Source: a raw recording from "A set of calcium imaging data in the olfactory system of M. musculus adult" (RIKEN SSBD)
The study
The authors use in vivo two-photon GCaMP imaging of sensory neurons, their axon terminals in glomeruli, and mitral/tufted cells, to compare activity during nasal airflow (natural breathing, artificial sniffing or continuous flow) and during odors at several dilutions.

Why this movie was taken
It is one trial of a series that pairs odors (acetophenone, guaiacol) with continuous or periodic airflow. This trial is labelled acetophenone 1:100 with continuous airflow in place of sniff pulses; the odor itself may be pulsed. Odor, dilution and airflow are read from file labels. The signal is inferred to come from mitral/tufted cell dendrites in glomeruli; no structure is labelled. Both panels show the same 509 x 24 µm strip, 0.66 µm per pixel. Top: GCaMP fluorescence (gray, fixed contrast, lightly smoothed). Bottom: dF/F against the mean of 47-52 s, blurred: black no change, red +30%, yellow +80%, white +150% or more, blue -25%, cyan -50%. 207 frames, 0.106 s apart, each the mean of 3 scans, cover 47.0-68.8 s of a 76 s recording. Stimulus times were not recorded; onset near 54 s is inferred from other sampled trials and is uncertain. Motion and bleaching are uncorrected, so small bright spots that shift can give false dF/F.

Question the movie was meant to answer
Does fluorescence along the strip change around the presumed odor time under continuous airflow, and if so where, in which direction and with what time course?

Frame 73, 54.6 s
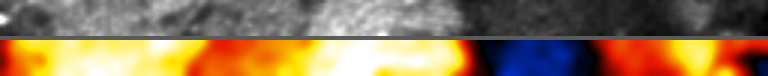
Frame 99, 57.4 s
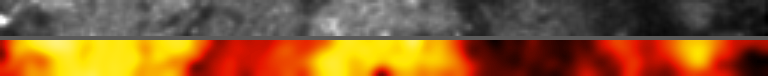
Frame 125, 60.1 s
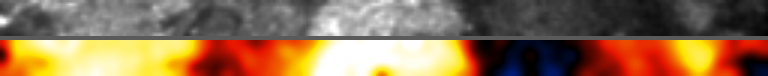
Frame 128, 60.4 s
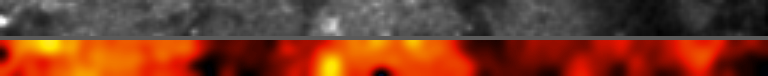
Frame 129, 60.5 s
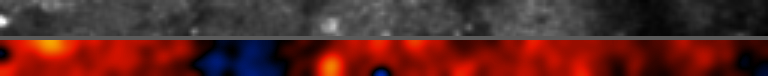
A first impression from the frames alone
One glomerulus swings in antiphase to its neighbours in all ten waves, and its dips and crests both drift upward. Seen: this domain falls at each wave peak (about -12% at 54.6 s, -17% at the first peak, about -7% by 60.1 s). It rises in the troughs, up to about 22%, and it turns upward while its neighbour is still about 80% above baseline. Known: periglomerular and short-axon cells inhibit tufts and axon terminals, and lateral inhibition is selective. Inference: phasic inhibition locked to ongoing input rather than to lingering calcium, with delayed excitation building up or inhibition depressing over the train. The steady change in balance over ten identical cycles is more informative than one suppressed glomerulus. Sensory input of opposite phase, including airflow displaced by odor pulses, would look similar.

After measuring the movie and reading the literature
One glomerulus dips whenever its neighbours light up
In six repeat recordings of one strip of mouse smell centre, one cluster of nerve-cell branches dimmed in all 60 odor waves just when its neighbours lit up, and its brightness crept up through each train and overshot afterwards; the cause is untested.

The strip crosses several glomerulus-like domains of, presumably, mitral/tufted dendrites. During ten 0.6 s odor waves most brighten together; one domain does the reverse.

What was not tested comes first. No terminals were imaged, nothing was blocked, and no valve or airflow trace exists, so the cause is unknown. Everything below concerns one glomerulus in one strip, probably in one animal.

The alternation is real. In 60 of 60 waves over six trials the target is dimmer at its neighbour's peak than at the next trough. In the main movie it falls to -27% while the neighbour reaches +276%, then swings between dips of -20 to -8% and crests of +19 to +38%, leading the neighbour by 165 degrees. In the four continuous-airflow trials (40 waves) the swing is 34-40 points, far above pre-odor fluctuation. In the two periodic trials it is not above the airflow-only rhythm; there odor changes its timing, from a quarter-cycle lead to 141-159 degrees, not its size. Scatter would have the wrong sign, the target is neither saturated nor at the display floor, and three-scan averaging cannot invert a wave.

The upward drift is also there but less secure. Dips rise in six of six trials, crests significantly in four. One trial, 113, moved by 5-7 µm during the train, so its drift does not count. After each train the target overshoots while, in most trials, its neighbour falls clearly below baseline.

The reader's mechanism is only partly supported. Under continuous airflow the first response is a dip without a prior rise, so delayed excitation alone fails. Phasic gain does not weaken in any trial, against depressing phasic inhibition. A slow build-up fits the continuous trials better (R2 0.49-0.78) than waning tonic suppression with rebound (0.32-0.48), but in the periodic trials the two nearly tie (0.71 vs 0.68; 0.78 vs 0.76). Because the target has its own airflow-timed drive, reduced or displaced sensory input is nearly as likely as circuit inhibition.

The nearest paper I opened, PMC8059884, shows suppressed glomeruli and slow facilitation over repeated inhalations; PMC6597857 shows inhalation-locked suppression. What remains is the wave-by-wave antiphase with a rising baseline in one glomerulus. The likely source paper, Iwata et al. 2017 (inferred), could not be read and may plot it. I class this as a new case of a known kind. Imaging this glomerulus's axon terminals with recorded valve and airflow signals would decide.

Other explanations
1. Reduced or displaced sensory input (airflow drive displaced, or receptor neurons inhibited by odor). For: without odor, periodic airflow alone makes D oscillate by 15-18%, leading C by 82-85 deg; with odor the lead is 141-159 deg and the swing is not larger than before odor. Suppressed M/T tufts almost never had excitatory glutamate input in published data (PMC8059884). Against: in continuous airflow no rhythm precedes odor, though tonic drive could still fall. About 40%.
2. Delayed excitation alone. Against: initial dip without a rise in 4 of 4 continuous trials. About 5%.
3. Waning tonic suppression plus offset rebound as cause of the drift. Against: poorer fit in 4 of 4 continuous trials; for: nearly equal fit in 2 of 2 periodic trials. About 25% as cause of the drift.
4. Waning phasic inhibition alone. Against: gain not smaller late in 6 of 6, overshoot unexplained. About 5%.
5. Optics, electronics, motion. Scatter has the wrong sign; raw changes are not proportional to C; motion could fake the slow drift in 113 only. About 5% for the alternation.
6. Blood flow or pH in the slow component: not excluded.

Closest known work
Nearest opened: PMC8059884 (Moran 2021), glutamate and calcium imaging of M/T tufts. Same: suppressed glomeruli (17% of significant responses anesthetized; 21% of glomerulus-odor pairs awake), facilitating or adapting change over repeated inhalations. Different: in the passages read, no glomerulus in wave-by-wave antiphase with rising dips and an overshoot.
PMC6597857 (opened): inhalation-locked suppression in 9% of MC and 2% of superficial tufted responses, also to clean air; somata, 0.25 Hz averages.
PMC8578712 (opened): suppressed M/T glomeruli persist under GABA-B block and vanish with glutamate-receptor block; not wave by wave.
PMC9145232 (opened): M/T coupling to 2 and 20 Hz odor pulses changes with GABA block; electrophysiology.
PMC8127944 (opened): plume following; cites rebound after inhibition in tufted cells; no antiphase in the passages searched. PMC3610170 (opened): sniff-linked dynamics; no antiphase in the passages searched.
PMC6367436 (abstract only): lateral inhibition from a few glomeruli.

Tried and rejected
Came out against a simple reading: periodic swing not above airflow-only null; waning suppression plus rebound nearly ties with build-up in periodic trials; trial 113 moved 5-7 µm; crest drift not significant in 2 of 6; fit only R2 0.49 in 118; phase is 139-175 deg over trials and cycles, not 180. In periodic trials D's right edge (x 570-590) carries the neighbours' phase.
Rejected: scatter, detector undershoot, saturation, display floor, sampling beat, phasic gain change alone, C-only linear model (R2 0.08-0.25). No consistent pre-odor C-D anticorrelation in continuous trials (r -0.16, 0.19, 0.16 in 114, 113, 117). Two papers were not in the open collection.

